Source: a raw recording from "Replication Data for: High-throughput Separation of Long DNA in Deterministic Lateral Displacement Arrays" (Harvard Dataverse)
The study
The authors drive stained, purified DNA by pressure through PDMS micropillar arrays designed to sort by size (deterministic lateral displacement), and record its lateral position at inlet and outlet. There are no cells or enzymes; transport is passive.

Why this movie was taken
It is one of many recordings varying pressure, concentration, DNA length or device. Here phage lambda DNA (48.5 kbp, 117 µg/mL) is mixed with a 0.25-10 kbp ladder (100 µg/mL) in 1x TE with Pluronic, at 100 mbar (about 760 µm/s in the gaps). Sample enters along one side, beside DNA-free buffer. The view is the outlet region. Two panels show the same region simultaneously through a colour splitter, unregistered: left lambda (YOYO-1), right ladder (YOYO-3); sides and dyes are inferred and bleed-through is uncorrected. Pillars are unstained (pitch about 18 µm, gaps 2.8 µm). Flow is right to left (inferred). 10x widefield, 1.6 µm/pixel; 220 frames, 51.7 ms apart, 50 ms exposure, 24.27-35.60 s of a 60 s recording; flow start unknown. Moving DNA is motion-blurred and apparent motion can be aliased. Contrast is fixed separately per panel (gamma 0.7), so brightness cannot be compared between panels.

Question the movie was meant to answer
How are the long and short DNA distributed across the array outlet at this concentration and pressure, and does this vary over time?

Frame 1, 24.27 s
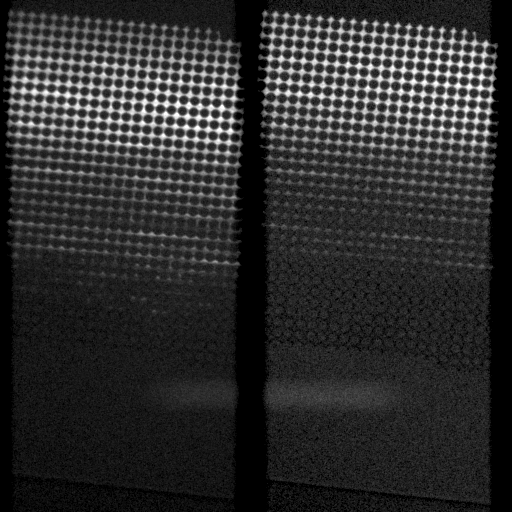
Pressure carries two populations of DNA through a forest of pillars: 48.5 kbp lambda coils (YOYO-1) and 0.25-10 kbp ladder fragments (YOYO-3). In deterministic lateral displacement, small molecules generally weave with the streamlines and keep their average course, while coils above a critical size are bumped sideways at each pillar. DNA complicates this because it is soft: shear in the gaps can stretch a coil and change its effective size. At 117 µg/mL, lambda coils probably overlap, so they may also move collectively and raise the local viscosity. The experiment asks whether the two populations separate at the outlet, and whether that holds steady.

DNA already fills the array, so this is flow in progress. The ladder is most intense from the presumed sample-side wall through about a dozen pillar rows, then fades, as expected for weakly displaced fragments. Lambda is depleted beside that wall, peaks several rows inward, and continues in discrete lanes toward the buffer, ending in a few scattered spots that may be single molecules or small clumps. Lambda has thus shifted sideways, but the overlap is broad and sorting incomplete. Faint ladder lanes matching lambda's outermost lanes could be bleed-through. Lambda's uneven intensity along its rows hints at fluctuating concentration, which later frames can test.

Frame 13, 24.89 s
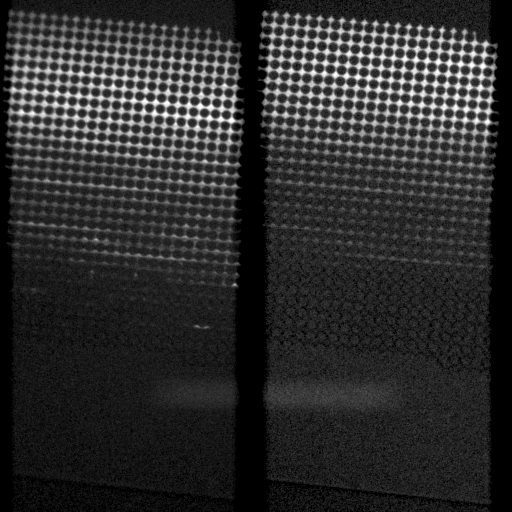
Lambda reaches the outlet unevenly, and the core of both populations draws in slightly where it enters: by 24.89 s the dense edges of lambda and ladder at the upstream side lie a little over half a row nearer the sample wall, while downstream rows have hardly changed. Along its outer lanes, short concentrated lambda segments run downstream within a row and are replaced by others in about a tenth of a second, so the lanes are paths supplied intermittently rather than as continuous streams. This supports the earlier hint of fluctuating concentration, although short-lived stretches of crowded lambda coils and uneven delivery from upstream are both possible causes.

One compact lambda object, several rows beyond the main population, enters at the upstream side and advances about 40 µm along its row in 0.1 s. This supports right-to-left flow. Most of its streak length could be blur at that speed, so the streak does not show that the DNA is stretched. It may be a small clump or one strongly displaced molecule.

The ladder panel's faint outer lanes shift with lambda's, but with about twice as much ladder-panel signal per unit of lambda as the isolated object carries. Bleed-through alone is therefore unlikely to explain them; ladder fragments carried along with lambda, or dye exchanged between the DNAs, probably add to it.

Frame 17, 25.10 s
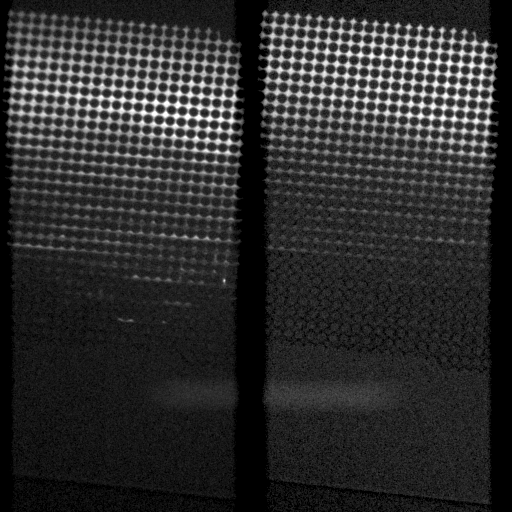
A denser, wider stretch of the main DNA stream is now entering at the upstream side. Over 0.2 s its dense edge there moves out by between half a row and one row toward the buffer, while the narrower stretch that preceded it reaches mid-field and draws the core in there, so lateral position is set partly by what upstream delivers and not only by size. The ladder's edge moves the same way at the same time. Short fragments may be carried with crowded lambda coils, although bleed-through could contribute. In other work, concentrated long DNA in pillar arrays forms viscoelastic waves that interfere with sorting (PMC10893274). That would fit, but one bulge cannot establish it.

The isolated lambda object travels about 125 µm along its row at a steady 600 µm/s, confirming right-to-left flow. By contrast, a compact lambda spot at the outer edge of the population hardly moves over about 0.1 s while neighbouring lambda passes downstream. It has probably snagged on a pillar, as a hooked molecule or small clump.

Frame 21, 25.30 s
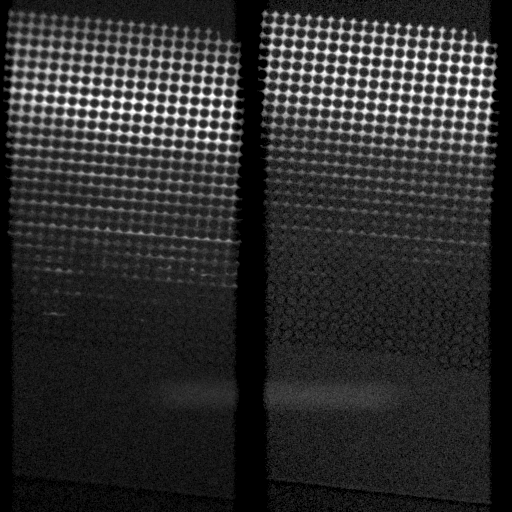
The pillar array keeps delivering lambda in packets, and the dense stretch that entered upstream is now moving downstream, widening the intense main stream toward mid-field. This favours uneven supply carried through the array, though a collective wave is not excluded. Farther out, one lambda lane fills progressively from upstream while a lane two rows beyond it drains, so the strongest outer lane shifts back about two rows toward the sample side. These are probably successive arrivals in different rows, because a short lambda segment keeps to its own row at about 700 µm/s with little change in length. The isolated object also keeps its row, at nearly 600 µm/s.

The snagged lambda spot holds for one more frame, then is gone by 25.20 s, consistent with a short-lived hook that flow pulled free. Another spot nearby stays almost still for about 0.1 s, possibly another brief snag.

Faint ladder-panel lanes appear and fade with lambda's, again more strongly than bleed-through alone would give, so a little ladder probably travels with the lambda rather than being displaced independently.

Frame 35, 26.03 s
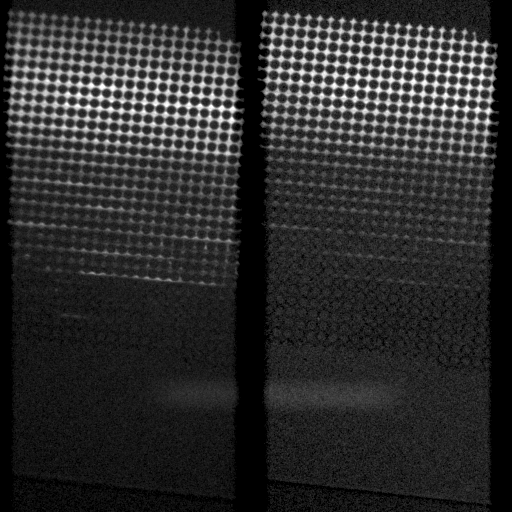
The array is still fed with a wide main stream of DNA: the dense lambda zone stays broad at the upstream side and now nearly reaches the downstream end, with the ladder's edge shifted the same way. At the speeds of the outer lanes, DNA crosses this view in about 0.6 s, so the widening has outlasted one transit. I would now call it a sustained shift in delivery rather than a short packet. Its cause lies upstream and could be feed variation or a slow collective fluctuation.

Outer lanes vary faster. The scattered spots beyond them have flowed out, and a long concentrated lambda segment has entered the outermost lane, its front advancing at roughly 500-650 µm/s while its tail has begun to leave the upstream side.

The first isolated object left downstream by about 25.4 s; a second follows in what looks like the same row at about 800 µm/s. Similar displacement is likely, but motion blur alone could account for its streak length.

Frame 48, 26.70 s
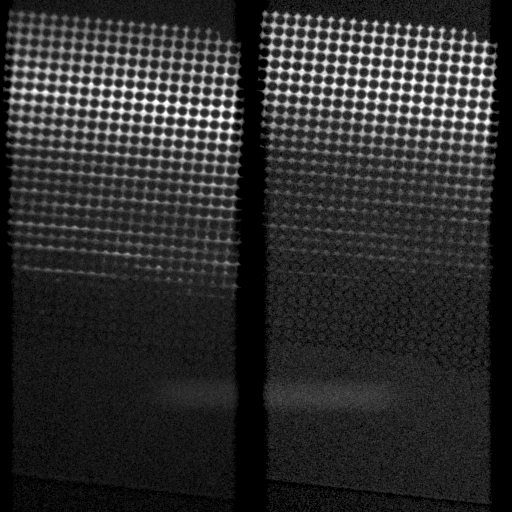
The main stream is now changing shape rather than simply narrowing. At the upstream side lambda loses its sharp outer step because it fills the rows just beyond, so its half-height edge moves about half a row toward the buffer and its faint edge about two rows, while the ladder's half-height hardly moves. Downstream, DNA that arrived earlier is still passing, and its densest part has drawn back toward the sample wall by up to about a row. The edge may be loosening as less crowded coils are displaced individually, but a changed upstream supply would look the same.

Lambda also fills the intermediate and outer lanes more evenly as this looser flank enters. The ladder panel's matching faint lanes remain too strong, relative to lambda, for bleed-through alone.

In the previously outermost lane, the long lambda segment leaves downstream at roughly 700 µm/s. After a gap, another enters and crosses, apparently nearer 1 mm/s, though its diffuse ends make this uncertain. Successive pulses reuse the same row, so this path persists while its supply is intermittent. The second isolated object has also flowed out.

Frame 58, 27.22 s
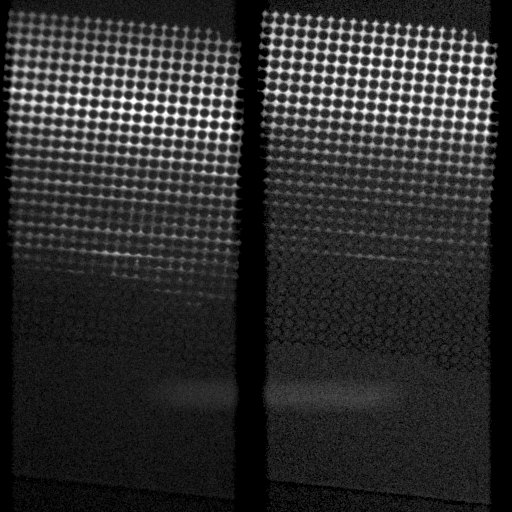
The array now carries a broader main stream: the loosened flank seen upstream has flowed through, and by 27.22 s lambda's half-height edge in mid-field and downstream lies just over half a row farther toward the buffer. The change reaches the downstream side about a third of a second after the upstream side, at roughly 600-700 µm/s, as expected for concentration carried by the flow. The ladder's edge follows by up to half a row, and the populations still overlap broadly.

In the fringe, a concentrated lambda segment enters near the end of the interval and keeps to one row. Its front advances at roughly 950 µm/s, supporting the earlier, uncertain estimate near 1 mm/s; my 600-700 µm/s speeds therefore do not describe all outer-lane transport. The fringe thus outruns the denser flank. Crowded coils probably make the fluid there more viscous, though position within the gap or depth could contribute. A matching ladder-panel segment is about twice as strong, relative to lambda, as for the first isolated object, so carried ladder or transferred dye probably adds to bleed-through.

Earlier, a compact lambda spot stayed almost still for at least 0.05 s in the outer fringe, probably a brief snag. Short lambda strands also span the spaces between neighbouring rows. They could be molecules changing lanes or draped around pillars, so lanes may not be perfectly isolated. A few faint objects travel beyond the fringe, suggesting that only a small fraction is displaced farther.

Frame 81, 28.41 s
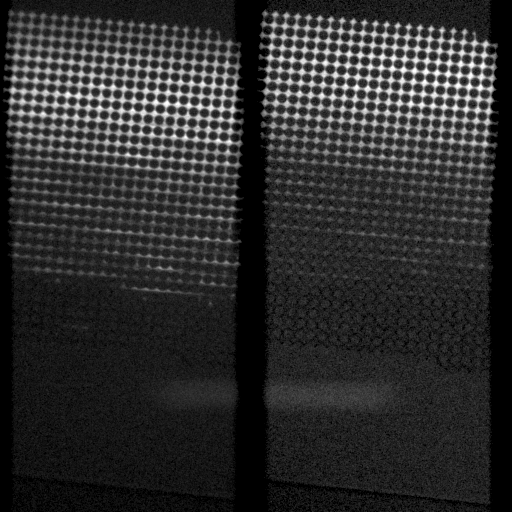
The array keeps carrying its broad main stream: over more than a second lambda's half-height edge wanders by only about half a row, so this is a lasting state rather than a fresh widening. The sharper step now seen in mid-field and downstream comes from the dim lanes just outside, which lose lambda over nearly two rows. The ladder's edge also stays within about half a row. Supply therefore varies separately in the core and its flank, and overlap still dominates.

In the outermost lanes, lambda hangs at one pillar for about 0.4 s, from about 27.7 to 28.1 s, while neighbouring DNA streams past. Short strands reach from it across to the next lane, as expected for a molecule or small cluster hooked around a pillar, and it then slips on downstream.

Beyond the fringe, a compact lambda object crosses at about 700 µm/s without leaving its row, and a fainter one later follows at about 750 µm/s, so strongly displaced DNA remains rare.

A lambda strand about 125 µm long now occupies an outermost lane. A fully extended stained lambda molecule is only about 20 µm long, and blur should add some 40-50 µm, so it is probably a train or entangled group of several molecules; its total signal, nearly twice that of the compact object, agrees. This favours lambda sometimes travelling collectively at the outer edge too.

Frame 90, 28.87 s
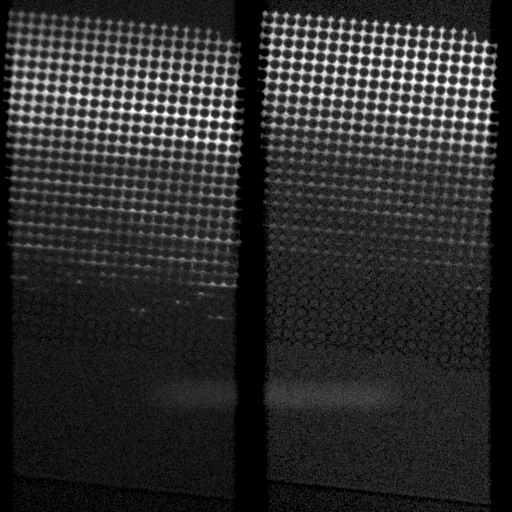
The sharp flank of the main stream is dissolving again after less than half a second. In mid-field and downstream, lambda's edge draws back by about half to one row while a concentrated core keeps entering upstream. The ladder's edge retreats by somewhat less. Lambda's distribution is thus still fluctuating, with broad overlap, and neither profile has settled.

The long lambda strand leaves along its outermost row at roughly 900 µm/s. Its faint ends seem to spread apart as it goes, which could be a molecular train loosening. Another segment enters an outermost lane at the end.

Beyond the fringe, several compact lambda objects arrive in neighbouring rows, so strongly displaced DNA comes in small bursts, not only as the rare singles I described. Two that I can follow keep their rows but advance at only about 350-450 µm/s, half the strand's speed. They may travel close to pillars, floor or ceiling, where flow is slower, or be delayed by repeated brief contacts; these frames cannot distinguish those.

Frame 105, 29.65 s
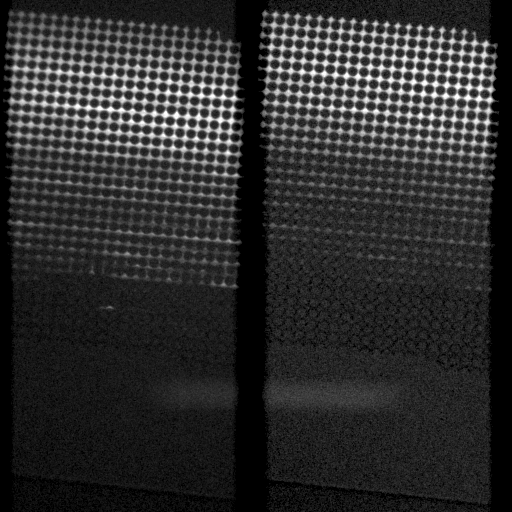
The array is again feeding in a broader main stream. At the upstream side, dense lambda has spread a little over half a row toward the buffer since the last note, and the ladder's edge has moved about as far. The narrow state was short-lived, which fits recurrent fluctuation in delivery or among crowded coils; overlap remains broad.

The burst of strongly displaced lambda has flowed out, leaving one compact object that entered later. The burst members keep their rows, but not one speed: one holds roughly 450-500 µm/s, others run near 550-600 µm/s, and one that entered at about 330 µm/s quickens to about 530 µm/s midway. Slow flow near pillars, floor or ceiling could set the steady speeds, while the quickening suggests release from a brief pillar contact or a shift into faster flow.

Meanwhile a fringe segment runs at nearly 800 µm/s, and the outermost lanes have thinned downstream while still supplied upstream. Short lambda strands again bridge adjacent rows there, probably draped around pillars or crossing lanes. One ladder-panel segment looks unusually strong relative to its apparent lambda counterpart, so carried ladder or transferred dye may add to bleed-through.

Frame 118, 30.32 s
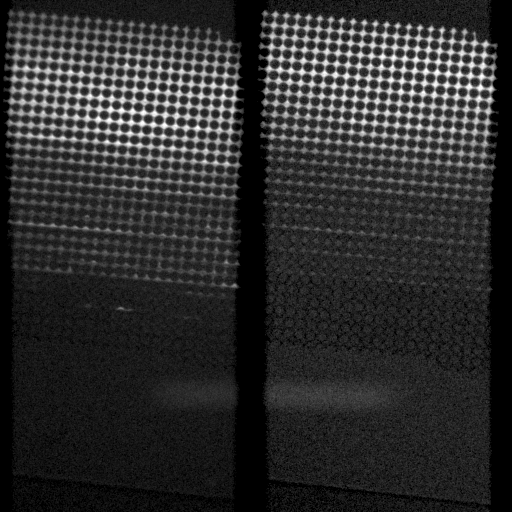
The array is carrying the broader main stream downstream: dense lambda, first seen upstream, now widens the core by about half a row in mid-field and downstream, and the ladder's edge shifts the same way. At the upstream side the outer edge holds, but the densest part of both populations has begun to pull back by about a row. Feed variation carried through the pillars fits best, though a travelling collective fluctuation would look similar, and overlap remains broad.

Beyond the fringe, one compact lambda object leaves downstream and a second enters about halfway through, following the same row. Both move steadily, at roughly 430 and 480 µm/s. Repeated use of a slow path supports slow flow over chance snags, although DNA travelling slowly because of its size or conformation remains possible.

Lambda thins in several fringe lanes, but one lane fills along its whole length and then starts draining from upstream, its tail retreating at very roughly 650 µm/s. Ladder-panel signal weakly mirrors it, probably bleed-through plus some ladder carried along or transferred dye.

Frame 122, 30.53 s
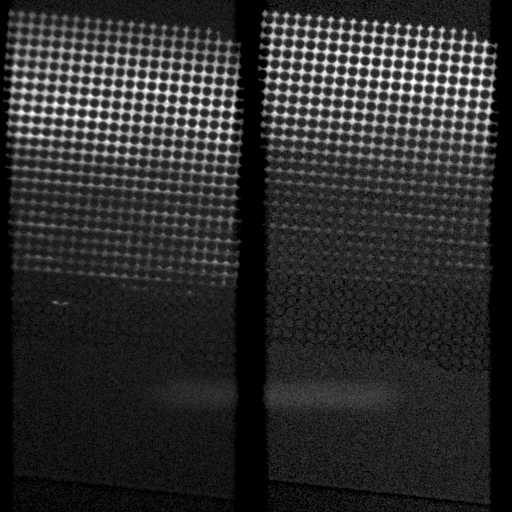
The array is passing its densest lambda patch downstream while the wide main stream starts to loosen at its source. That patch travels roughly 100 µm at about 500-600 µm/s, slower than the 900 µm/s or so typical of outer-lane trains. This fits concentration variation carried by a flow that crowded DNA slows locally; a collective wave moving with the fluid is not excluded. At the upstream side, the core's outer flank softens by about one row and the ladder's edge eases back too. If this persists, another narrow state is probably arriving.

In the fringe, the lane that had filled keeps draining from upstream, while lambda refills several neighbouring lanes from the same side. Ladder-panel signal follows them, more strongly than it follows isolated objects, so bleed-through is probably not its only source.

The compact object beyond the fringe keeps its row at about 480 µm/s, now with a curved outline, perhaps following streamlines around a pillar. A short segment inside the fringe moves at a similar roughly 450 µm/s, so slow transport is not confined to the farthest-displaced DNA.

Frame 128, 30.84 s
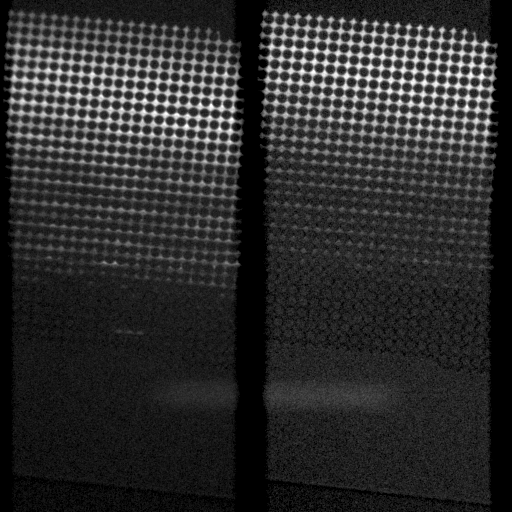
The array is now passing the narrower state downstream, as the previous loosening suggested. The dense lambda patch has mostly flowed out and the downstream core is dimmer; its buffer-side edge and the ladder's have both drawn back by about one row. Concentrated lambda still enters upstream in a tighter core with a soft flank, so supply is reduced rather than cut off. A change appearing first upstream and then downstream fits carriage by the flow, although a collective fluctuation moving with the fluid remains possible.

The slow object beyond the fringe leaves at roughly 450 µm/s. A new lambda object, about two rows farther toward the buffer, enters and crosses at about 950 µm/s along its own row. Far displacement therefore does not mean slow travel; the difference may reflect position within the gap or channel depth, or size and conformation. Its roughly 45 µm streak can be all blur at that speed. Meanwhile the outermost fringe lanes thin downstream.

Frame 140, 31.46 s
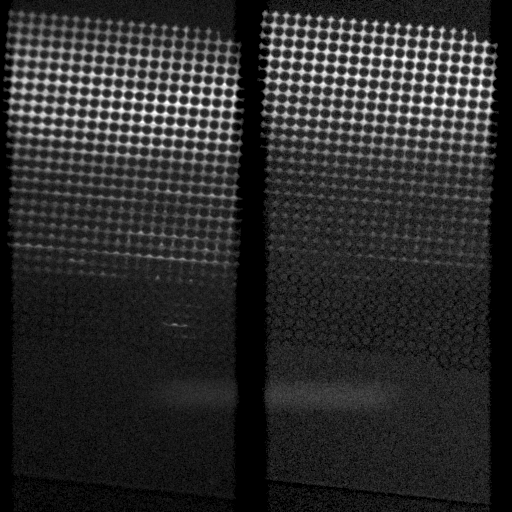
The array keeps its narrower core for about one transit of flow, so the narrowing is not just a brief gap. Upstream width barely changes, while downstream the ladder recovers by about half a row toward the buffer and lambda by less. That small rebound is within the drift seen before, and the populations still overlap broadly.

The fringe reorganises more. Several intermediate lanes thin, but one outermost lane fills until lambda runs along nearly its whole visible length. It stays supplied for about 0.4 s, so delivery to these lanes can be sustained as well as pulsed. Closely spaced molecules or an entangled train could explain this. Near 31.05 s lambda briefly outlines a single fringe pillar as a ring, probably a molecule draped around it. Ladder-panel signal follows the filled lane only weakly, though still more than bleed-through alone would give.

The fast object leaves at roughly 900 µm/s. A new group of compact lambda objects then enters across neighbouring rows; the two clearest move together at about 550-650 µm/s. This repeats the earlier burst, so far-displaced DNA probably sometimes arrives as clusters released or delivered together upstream, though chance grouping remains possible.

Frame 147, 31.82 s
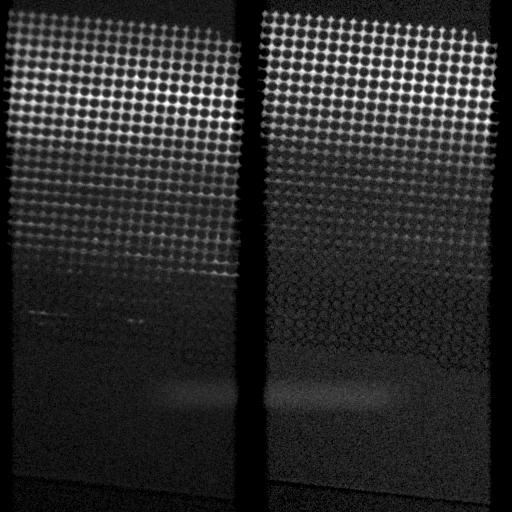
The array is passing into its narrowest state so far. At the upstream side and in mid-field, the edges of dense lambda and of the ladder have both drawn toward the sample wall by between half a row and a full row in under 0.4 s; downstream they have moved less, because the change is still arriving. Both populations also thin together, which points to less DNA being delivered rather than to lambda alone being displaced less, and the broad overlap persists.

The outermost lane that stayed supplied for about 0.4 s now drains: its concentrated segment leaves downstream at very roughly 850 µm/s with little behind it. Near the end, a new lambda segment enters about one row farther toward the buffer, so the outer limit of lambda depends on where each parcel is delivered as well as on molecular size. A faint ladder-panel match probably combines bleed-through with some ladder carried along or transferred dye.

Beyond the fringe, two compact lambda objects follow the same row, the first at about 600 µm/s and the second nearer 500 µm/s, so their spacing grows. A shared row therefore does not fix speed; position within the gap or depth, or conformation, may differ. The leader's streak lengthens late to about 60 µm, beyond the roughly 30 µm expected from blur, perhaps a small cluster loosening or a faint companion trailing it.

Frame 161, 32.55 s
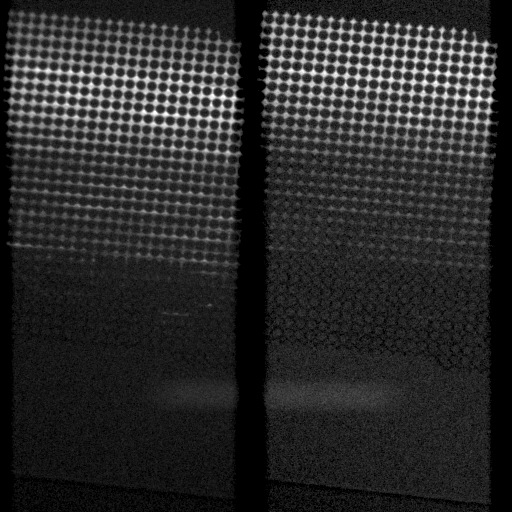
The array is sending lambda down its outer lanes in successive trains. The segment that entered at the outer limit crosses and leaves, then a second follows about one row nearer the sample side. Both move at roughly 0.9-1.1 mm/s. That exceeds the nominal 760 µm/s, as expected if they ride the fast centre of the gaps, provided that figure is a mean. Each is over 100 µm long, too long for one stretched molecule plus about 50 µm of blur, so they are probably groups. A short segment finally re-enters the first train's row, so the outer limit alternates with delivery. Faint ladder-panel matches probably combine bleed-through with carried ladder or transferred dye.

The core becomes the narrowest yet. Its upstream edge widens briefly near 32.1 s and then falls back, while in mid-field and downstream both lambda and the ladder end about half a row or more nearer the sample wall. The core signal of both is now about a sixth below its level near 30.5 s while the DNA-free background is almost unchanged, so less DNA is reaching the outlet. Overlap remains broad.

Beyond the fringe, the trailing object leaves at a steady 500 µm/s or so. Among new arrivals, one keeps its row at nearly 800 µm/s.

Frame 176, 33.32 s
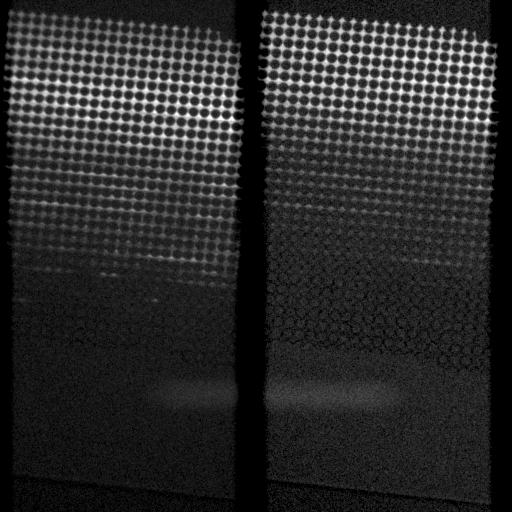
The array is starting to refill its core from upstream. By 33.32 s the dense edges of lambda and ladder at the upstream side have moved out by nearly a row toward the buffer; in mid-field and downstream lambda has regained about half a row, and the ladder's downstream edge has not yet followed. This sequence again fits concentration variation carried by the flow, and overlap remains broad.

In the fringe, lambda still travels in pulses. An outer train crosses at roughly 900 µm/s, an inner-lane segment moves at nearly 850 µm/s, and a new train enters what looks like the same outer row about half a second after the earlier one. A matching ladder-panel segment probably reflects bleed-through plus carried ladder or transferred dye.

Beyond it, one compact lambda object keeps its row at a steady 550-600 µm/s for half a second. Another appears upstream, advancing at about 350 µm/s, then speeds up to roughly 700 µm/s within its row. Speed is therefore not fixed by row or molecule; it was probably slowed by brief pillar contact, or shifted into faster flow within the gap or channel depth.

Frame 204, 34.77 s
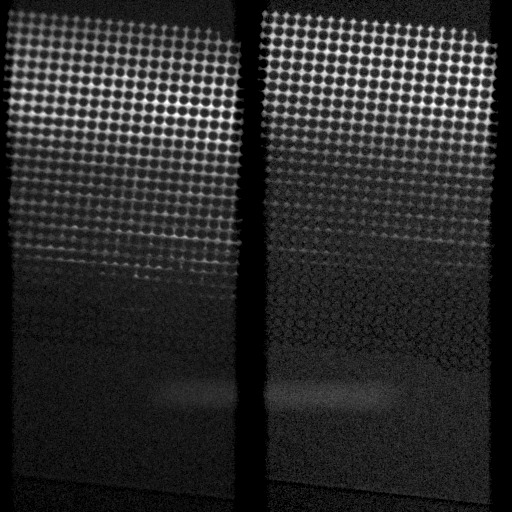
The array passes another broad episode, but only a partial recovery. From about 33.8 s the core of lambda widens at the upstream side, and by 34.05 s it ends there in a sharp step a little over one row nearer the buffer. The step reaches mid-field by about 34.2 s and downstream more weakly by about 34.3 s, then softens. Even at its widest the core stays about half a row short of the broad states near 30 s, and both populations remain dimmer than then. Arrival upstream first again fits variation carried by the flow.

The ladder's edge moves out with it by about two-thirds of a row. Crowded lambda coils may carry short fragments sideways, or both may follow the same shift in supply; bleed-through adds uncertainty but is too weak to account for all of it. Either way, the populations shift together rather than separate.

In the fringe, an outer train crosses early, and by the end lambda occupies two outer lanes along much of their length. Several compact lambda objects pass beyond it around 34.3 s, another brief burst, leaving only faint streaks. They are too widely spaced in time here to match individually, so I give no new speeds.

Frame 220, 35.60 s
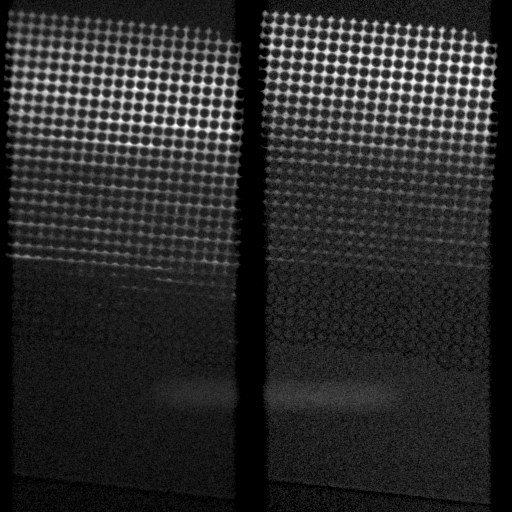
The array closes the recording with lambda and ladder still overlapping and the boundary still fluctuating, but with less DNA arriving than at the start. The core first narrows and softens by about a row. From roughly 35.3 s, dense lambda enters upstream with a sharper flank, and its front runs into mid-field at about 500 µm/s in the denser rows and nearer 700 µm/s at the flank, while downstream rows remain soft. The ladder's downstream edge has drawn back by about half a row to one row. This again fits variation carried by the flow, slowest where DNA is most crowded; the cause could be uneven supply or collective motion of crowded coils, which this view cannot separate.

In the fringe, one lambda train leaves at nearly 1 mm/s, and another fills the outermost rows and is leaving at the end. Beyond it, a small lambda group enters; its brightest member keeps its row at about 750 µm/s while fainter neighbours appear to lag.

Over 11 s, lambda stays shifted toward the buffer. Brief changes of width ride on a slower one: both cores narrowed together between about 30.4 and 32 s and have only partly recovered, so neither profile settles and sorting shows no lasting improvement.

